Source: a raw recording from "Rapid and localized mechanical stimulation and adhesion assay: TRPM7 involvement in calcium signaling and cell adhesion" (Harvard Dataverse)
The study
The authors vibrate the soft gel beside human umbilical vein endothelial cells (HUVECs) with a glass probe and record calcium. One series varies gel coating to vary adhesion; another compares TRPM7 siRNA with non-targeting siRNA.

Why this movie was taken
It is one of many recordings in the coating series, not selected for what it shows. The 20 kPa polyacrylamide gel had no crosslinker or fibronectin (NOTREAT, read as the paper's "No Fn"); no siRNA, judging from the file name. Left: DIC. Right: same field, YPet/ECFP ratio of the Cameleon sensor (higher = more calcium), log scale: blue 1.5 or less, cyan 2.0, green 2.7, yellow 3.7, red 5 or more. Brightness follows sensor fluorescence; colour in dim areas is unreliable. Widefield, 40x, 37 °C; about 0.4 µm per pixel (inferred). The 17 frames are unevenly spaced: 0, 30, 60, 90, 120, 215, 221, 231, 242, 252, 266, 279, 289, 319, 349, 379, 409 s. The stimulus (about 207 Hz, probe reportedly 6 µm from the cell edge) falls in the unfilmed gap between frames 5 and 6; probe position is not logged. Fluorescence was smoothed and background-subtracted, without bleach or drift correction.

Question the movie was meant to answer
Does the calcium ratio in a cell on uncoated gel change after local vibration and, if so, when, where and for how long?

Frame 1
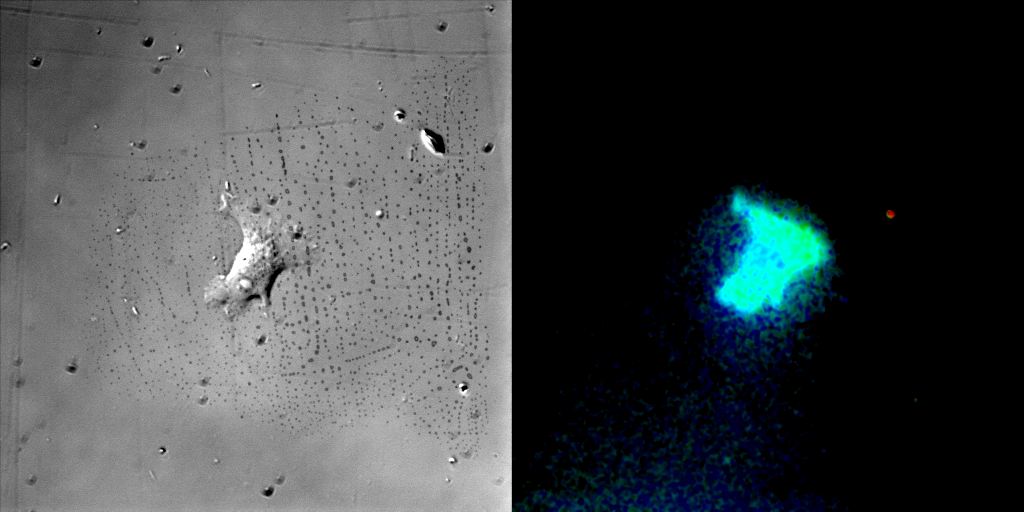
A single endothelial cell is sitting on a soft gel that offers it no deliberately attached fibronectin, so integrins should find few firm anchors, although serum proteins or the cell's own matrix could still supply some. Endothelial cells normally keep cytosolic calcium low by pumping it out across the plasma membrane and into the endoplasmic reticulum. Mechanical force can raise it by opening membrane channels, TRPM7 being the candidate in this study, and by triggering store release. Cameleon reports this because calcium-bound calmodulin folds onto its M13 peptide, bringing ECFP and YPet together and raising the ratio. The experiment asks whether gel vibration still reaches that machinery when adhesion is poor.

The cell is attached but compact, roughly 45–50 µm across: DIC shows a thick, granular body, a narrow arm, short processes at the opposite end and a thin, faint sheet on one flank. Its ratio is nearly uniform at about 2.0–2.3, with no local hotspot, which fits an unstimulated baseline, though one frame cannot exclude slow oscillations. The ratio is slightly higher along the thin flank; that could be real peripheral calcium, but background subtraction in thin, dim cytoplasm could equally produce it. The halo beyond the cell is too dim to read as calcium.

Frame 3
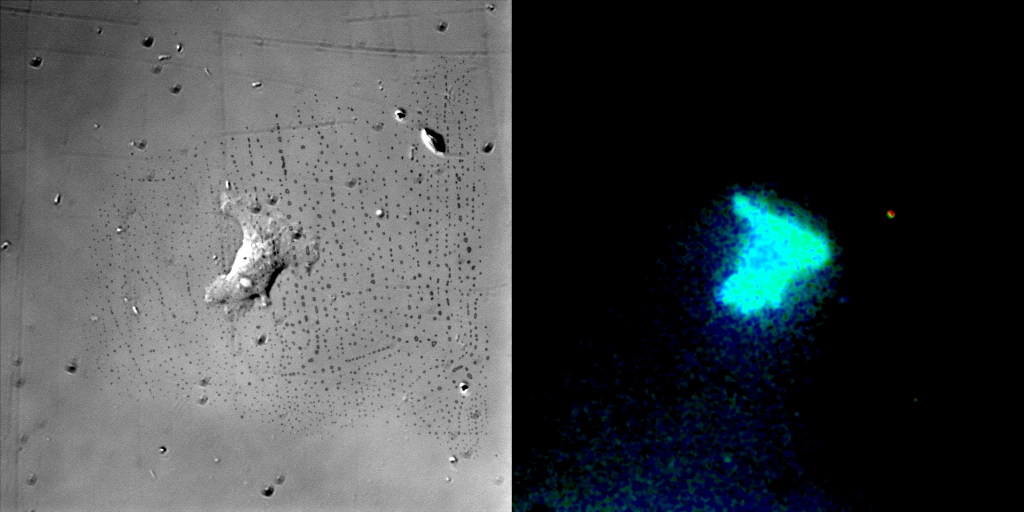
The cell keeps its cytosolic calcium near baseline while its thin margin rearranges. This is all before stimulation; the recording schedule puts this third frame at 60 s rather than the labelled 51 s. The Cameleon ratio stays near 2.0–2.2 with no spike or travelling wave, so calcium entry and release appear balanced by pumping, although brief transients between frames could be missed. The slight flank elevation fades a little without any wider change, too weakly to call a calcium event.

In DIC the flank sheet raises a ruffled outer edge and moves out by about 1 µm, and the sensor outline grows by about 12% at that tip. At the same time a finger-like process on the lower flank, about 7 µm long at the start, shortens to roughly half. Actin-driven protrusion with retraction elsewhere could produce this, suggesting that the cell still finds some grip without added fibronectin. Later shape change or small ratio drift therefore cannot automatically be credited to vibration.

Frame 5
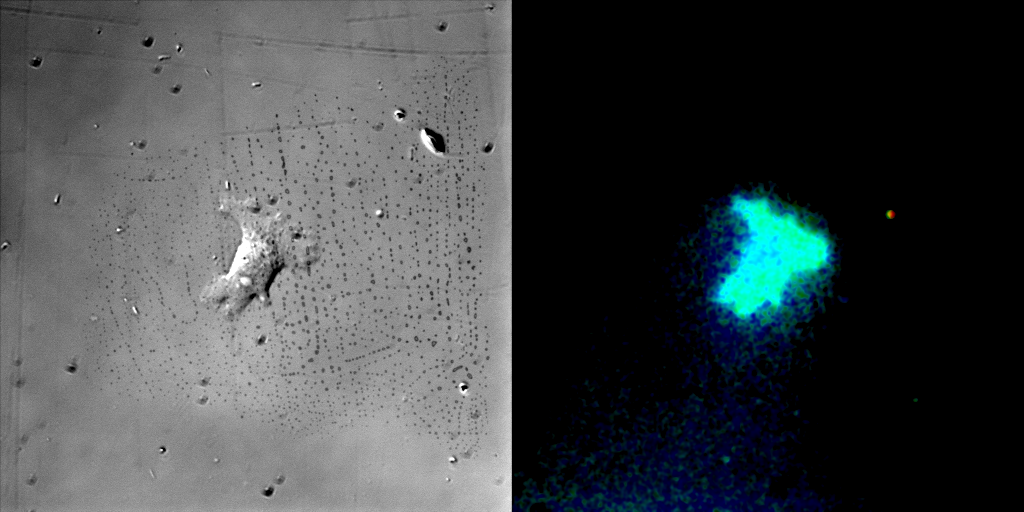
The cell is remodelling its ends while holding calcium near baseline. Between 60 and 120 s by the recording schedule, the lower end pushes out slightly as short, thin lobes separated by a notch, and the tip of the narrow arm becomes blunter. Beside it, the finger-like process on the lower flank goes on withdrawing, to a short stub with a rounded tip. The lobes also appear in the sensor outline, so this is a real change in cell shape. Actin-driven protrusion in one place with retraction in another is the probable cause, as expected of a cell testing a surface with few firm anchors, although neither actin nor adhesions are labelled.

Cameleon stays around 1.9–2.2. The thick centre reads slightly lower than the margins, dips a little midway and recovers, too weakly to call a calcium event. This is the last frame before vibration, so it sets the reference: calcium is steady at this sampling, but cell shape is not, and part of the lower flank is already pulling in.

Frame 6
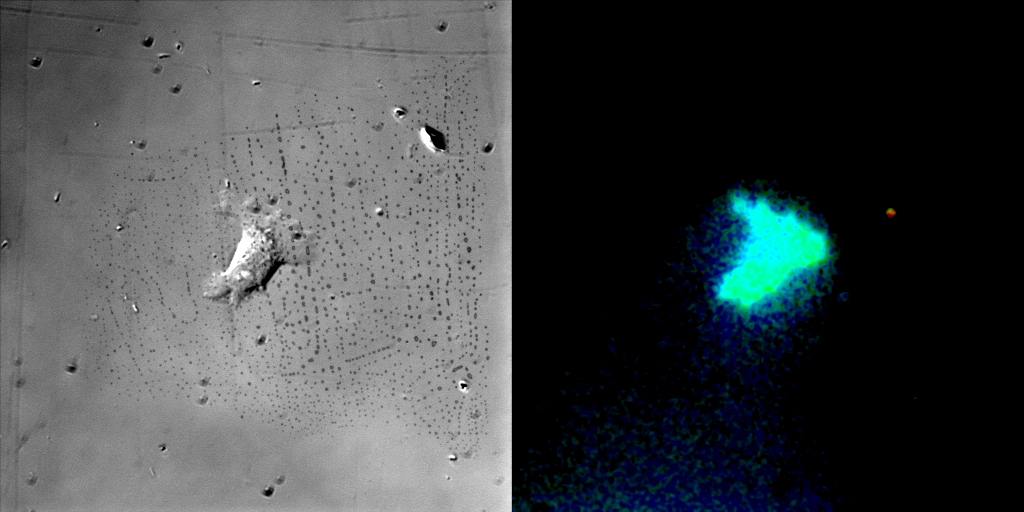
The cell has now been vibrated: this first frame after the stimulus was taken at 215 s, not the labelled 128 s, 95 s after the previous one. The cell shows no large calcium rise. The lower end and flank tip read about 2.1–2.2 and the centre about 2.0, at most some 5% above the last frame before vibration. In related work on fibronectin-coated gels, a change under 10% was scored as no response [PMC3203865]. Weak calcium entry or the tail of a recovering transient could cause this, but so could cell thickening, movement between the two channel exposures or drift in the ratio. Imaging reportedly resumes as soon as the probe is lifted, so an unseen spike would have had to clear quickly.

The cell has pulled in the lobes it extended before vibration, closing the notch. The lower edge is about 2.4 µm further in, the stub on the lower flank has almost gone, and the sensor footprint is about 6% smaller, while the flank sheet remains spread. Actomyosin contraction with loss of weak adhesions is a likely cause. Because the lower flank was already retracting, this withdrawal cannot be pinned on vibration.

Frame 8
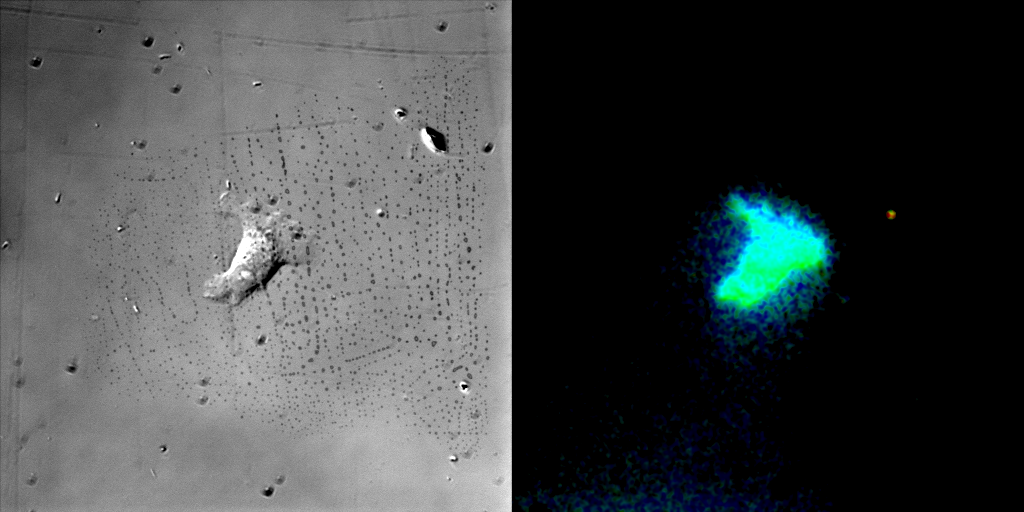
The cell shows no global calcium spike, but its ratio becomes uneven between 215 and 231 s on the recording schedule. At 221 s it is essentially unchanged, so no decaying transient is evident. By 231 s the lower end and adjoining lower flank average about 2.25, with a narrow band reaching about 2.5, while the centre stays near 2.1 and the opposite upper flank falls to about 1.9.

Local calcium entry, perhaps through mechanically gated channels, could raise one side, with pumps and buffers limiting its spread. But a rise along one edge paired with a fall along the other is also what a slight shift between the YPet and ECFP exposures produces, and a non-cellular speck reads higher on the same side at this time. That makes an artefact more likely, though the raised band reaches into the thick lower body. If it is calcium, it should persist or spread without an opposite-edge deficit.

The cell continues to draw in: its sensor footprint shrinks by a further 3% or so, and the last of the stub on the lower flank is disappearing into a straightening edge, probably under actomyosin tension.

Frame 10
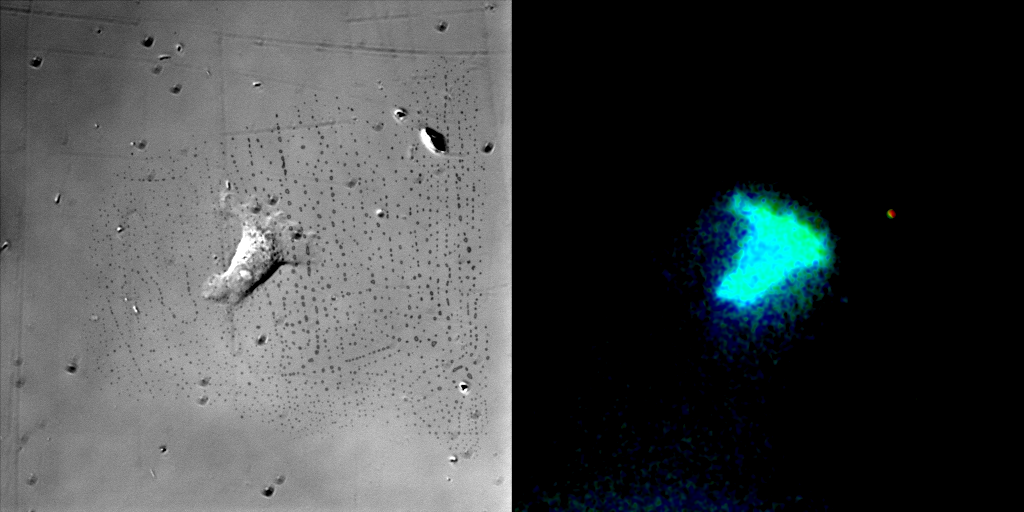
The cell returns to baseline without a calcium spike, and the uneven ratio from the last note does not persist. On the recording schedule this interval is 231 to 252 s. The lower end and adjoining flank fade from an average of about 2.25 through about 2.2 at 242 s to about 2.0, while the upper flank edge, previously low, rises from 1.9 to about 2.2.

Pumping by the plasma-membrane and endoplasmic-reticulum calcium ATPases could clear a small local rise in about 20 s, but would not by itself reverse the gradient. A shift between the YPet and ECFP exposures would, and the non-cellular speck's own gradient reverses over the same interval, so the lower-side rise now looks more like an artefact than local calcium entry, though a small real component remains possible.

The cell keeps its compact body, spread flank sheet and narrow arm, but by 242 s the last remnant of the process on the lower flank has gone. That flank now forms a smooth, taut edge between the lower end and the sheet, as contractile tension between two anchored ends would produce. So far, the filmed post-vibration period shows no sustained calcium response; a brief one during the unfilmed gap remains untested.

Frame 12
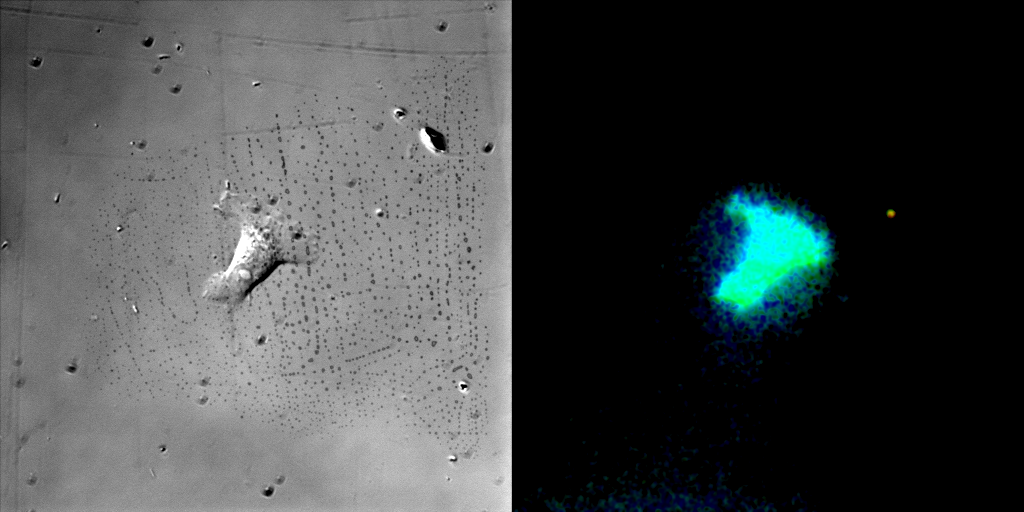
The cell still shows no calcium spike or spreading wave. Instead, the uneven ratio along its lower side comes back between 252 and 279 s on the recording schedule. At 266 s the cell is near 2.0–2.2, slightly higher at the flank tip. By 279 s the lower end and adjoining flank average about 2.2, with a narrow band reaching about 2.4; the centre stays near 2.0, and the upper flank edge loses its slight elevation.

Repeated local calcium entry is possible, but the same edge rising as the opposite one falls again favours misalignment between the YPet and ECFP exposures. A bright speck away from the cell, which has no calcium machinery, shows its ratio gradient reversing in the same direction.

The cell becomes more active at its margins. By 266 s a thin spike about 4 µm long stands out from the smooth lower flank and is still there at 279 s; as that edge is still drawing in, it is probably a retraction fibre, though a new filopodium would look the same. The arm tip raises bright ruffles and its sensor area grows by about a sixth, and the flank sheet shows a more distinct, ruffled rim, all probably driven by actin.

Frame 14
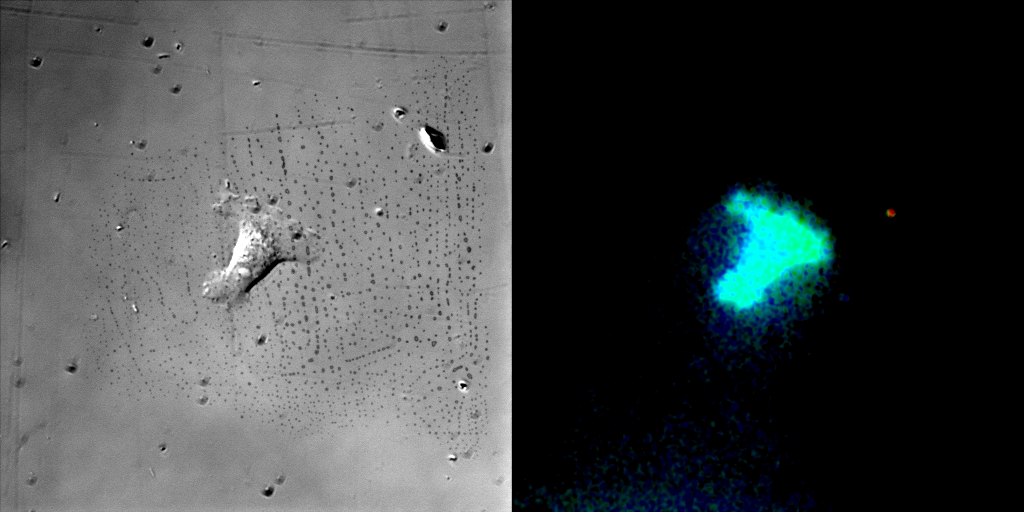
The cell settles back to a nearly uniform calcium baseline, and no spike or wave follows the second rise along its lower side. On the recording schedule this interval is 279 to 319 s. The Cameleon band at the lower end and adjoining flank has mostly gone by 289 s, and by 319 s the body reads about 2.0–2.2, slightly higher toward the flank tip and upper flank edge.

Calcium pumps could clear a small local rise within 10 s. However, the elevation has again moved toward the opposite edge, and the ratio gradient across the non-cellular speck reverses with it, so channel misalignment remains the better explanation than repeated calcium entry.

The cell slowly re-spreads. The thin spike on the lower flank shortens by 289 s and is gone at 319 s, when a thin sheet occupies the angle between the lower end and that flank. The lower end becomes blunter but does not lose area; the arm tip keeps ruffling and enlarges by roughly a tenth, while the smooth lower flank draws in slightly more. Actin-driven protrusion at both ends with contraction between them would explain this.

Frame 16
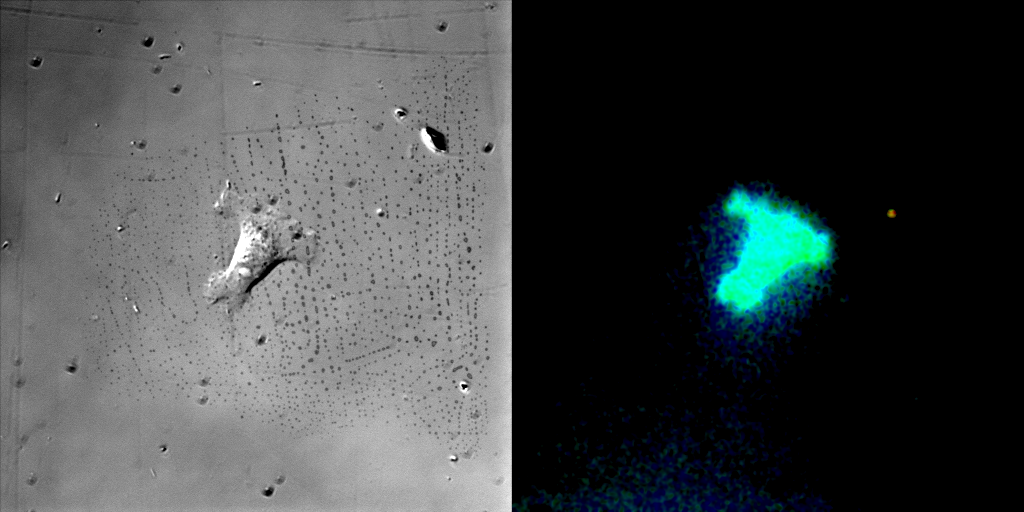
The cell keeps its calcium near baseline, with only a third, weaker version of the lower-side rise. On the recording schedule this interval is 319 to 379 s. At 349 s the body still reads about 2.0–2.2, slightly higher at the flank tip. By 379 s the flank tip averages about 2.2, the lower end about 2.15 and the centre about 2.1, each only 3–4% higher than at 319 s, with no spike or wave. The upper flank edge falls at the same time. A weak general calcium rise cannot be excluded, but changes this small are within ratio drift, and the edge-to-edge pattern again suggests channel misalignment.

The cell goes on extending its arm, whose sensor area grows by about 15% as its tip keeps ruffling. Its lower end changes shape rather than size: the thin sheet in the angle beside the lower flank spreads and a notch begins to separate it from the older lobe. Both are probably actin-driven. Remodelling of this end was under way before vibration, so it need not be a response to it. The flank sheet again shows a clear rim.

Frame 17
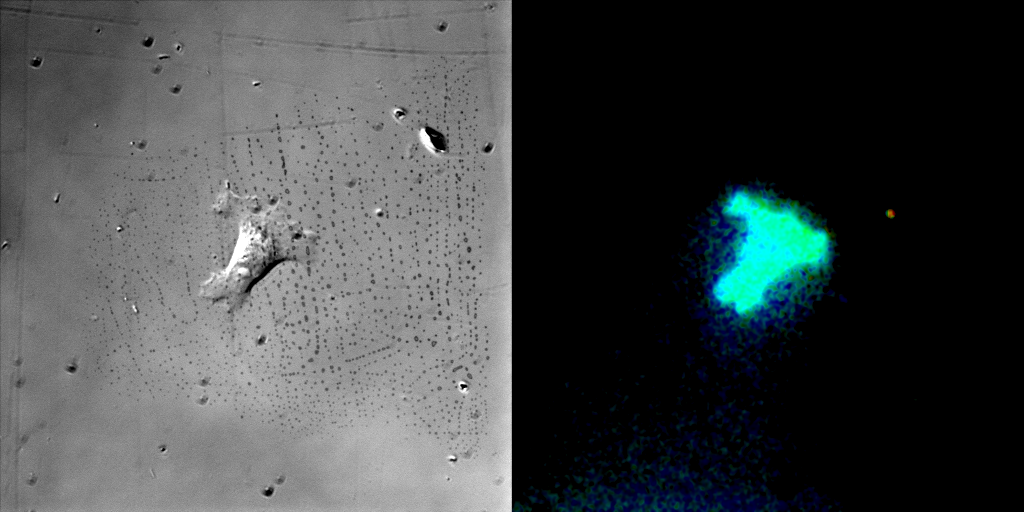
The cell ends the recording with calcium at baseline and its lower end protruding again. Between 379 and 409 s, the weak third rise fades: the lower end falls slightly, from about 2.15 to 2.1, while the upper flank edge rises to about 2.2. Calcium pumping could lower one end, but this edge-to-edge reversal again fits channel misalignment better.

The lower end gains about 5% in area and extends as two short lobes separated by a notch, in both DIC and sensor. This resembles its shape just before vibration, so the cell still remodels this end, probably by renewed actin-driven protrusion. The arm keeps the size it has gained, and the rim of the flank sheet ruffles and draws back a little.

Across the filmed period from 215 to 409 s, this cell shows no convincing calcium response in any region, and its whole-cell ratio stays within about 3% of its earlier value. A transient that rose and cleared in the unfilmed 95 s remains possible, and one cell cannot show whether missing fibronectin, probe placement or cell variability explains the apparent silence.

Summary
Endothelial cells keep cytosolic calcium low by pumping it out of the cell and into the endoplasmic reticulum. In HUVECs on fibronectin-coated gels, vibration lets calcium in through stretch-activated channels, and store release then spreads the rise; actomyosin contractility supports the full response [PMC3203865]. Poor adhesion could weaken that chain. Cameleon reports calcium as a higher YPet/ECFP ratio. This cell, on gel without added fibronectin, held a ratio of about 1.9–2.2 from 0 to 120 s while its margins remodelled. Vibration fell in the gap before 215 s. From then to 409 s no large spike, wave or sustained rise appeared, and the whole-cell ratio stayed within about 3% of baseline. The lower side rose modestly at 231 and 279 s, and weakly at 379 s, but the opposite edge fell each time, and across the recording the gradient over a non-cellular speck tended to tilt the same way (correlation about 0.6), favouring channel misalignment. The cell's footprint shrank by about 9% between 120 and 231 s, then recovered most of that by 409 s as the arm grew and the lower end became two-lobed again, probably through actomyosin contraction followed by actin-driven protrusion.

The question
The movie answers partly. The frames at 0–120 s set the baseline, and those at 215–409 s show no convincing calcium change in any region. The best candidate is the lower edge at 231 and 279 s, averaging about 2.2–2.3 with a narrow band at 2.4–2.5 and lasting roughly 10–20 s, but its pattern looks more like misalignment than calcium entry. A large response still present at 215 s is ruled out. Two fibronectin-coated cells recorded the same way did respond: one rose cell-wide to the top of the scale and took over a minute to recover, the other rose at one end for about 30 s. A response like either would have been seen here. Of three other uncoated cells, two showed no convincing rise, but one rose strongly on one side and recovered within 15 s of the first frame, so a brief local response in this cell could have been missed. With an unlogged probe position and so few cells, the apparent silence cannot be attributed to poor adhesion.

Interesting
First, the cell redistributes its spread area without any large calcium change. After 231 s the arm grows by about half while the lower flank, already receding before vibration, continues to draw in. I am confident of the shape changes, but not of the cause. Imaging labelled actin and paxillin with calcium, with and without a myosin inhibitor, would test it.

Second, a finger-like process on the lower flank shortens from 0 to 120 s, is almost gone at 215 s and has vanished by 242 s, leaving a smooth edge. A thin spike then stands there from 266 to 289 s and is replaced by a thin sheet. Contractile tension between two anchored ends could shape the edge. Since the process was shrinking before the stimulus, vibration at most hastened its loss. Unvibrated controls, filming through the stimulus and traction microscopy would help.

Third, another uncoated cell in this series did show a clear local rise, so missing fibronectin does not abolish the response in every cell. Perhaps the deposited matrix, or the probe's distance, decides which cells respond. I am confident of the rise but not of the reason. Integrin and fibronectin staining after recording, with the probe position logged, would separate these.

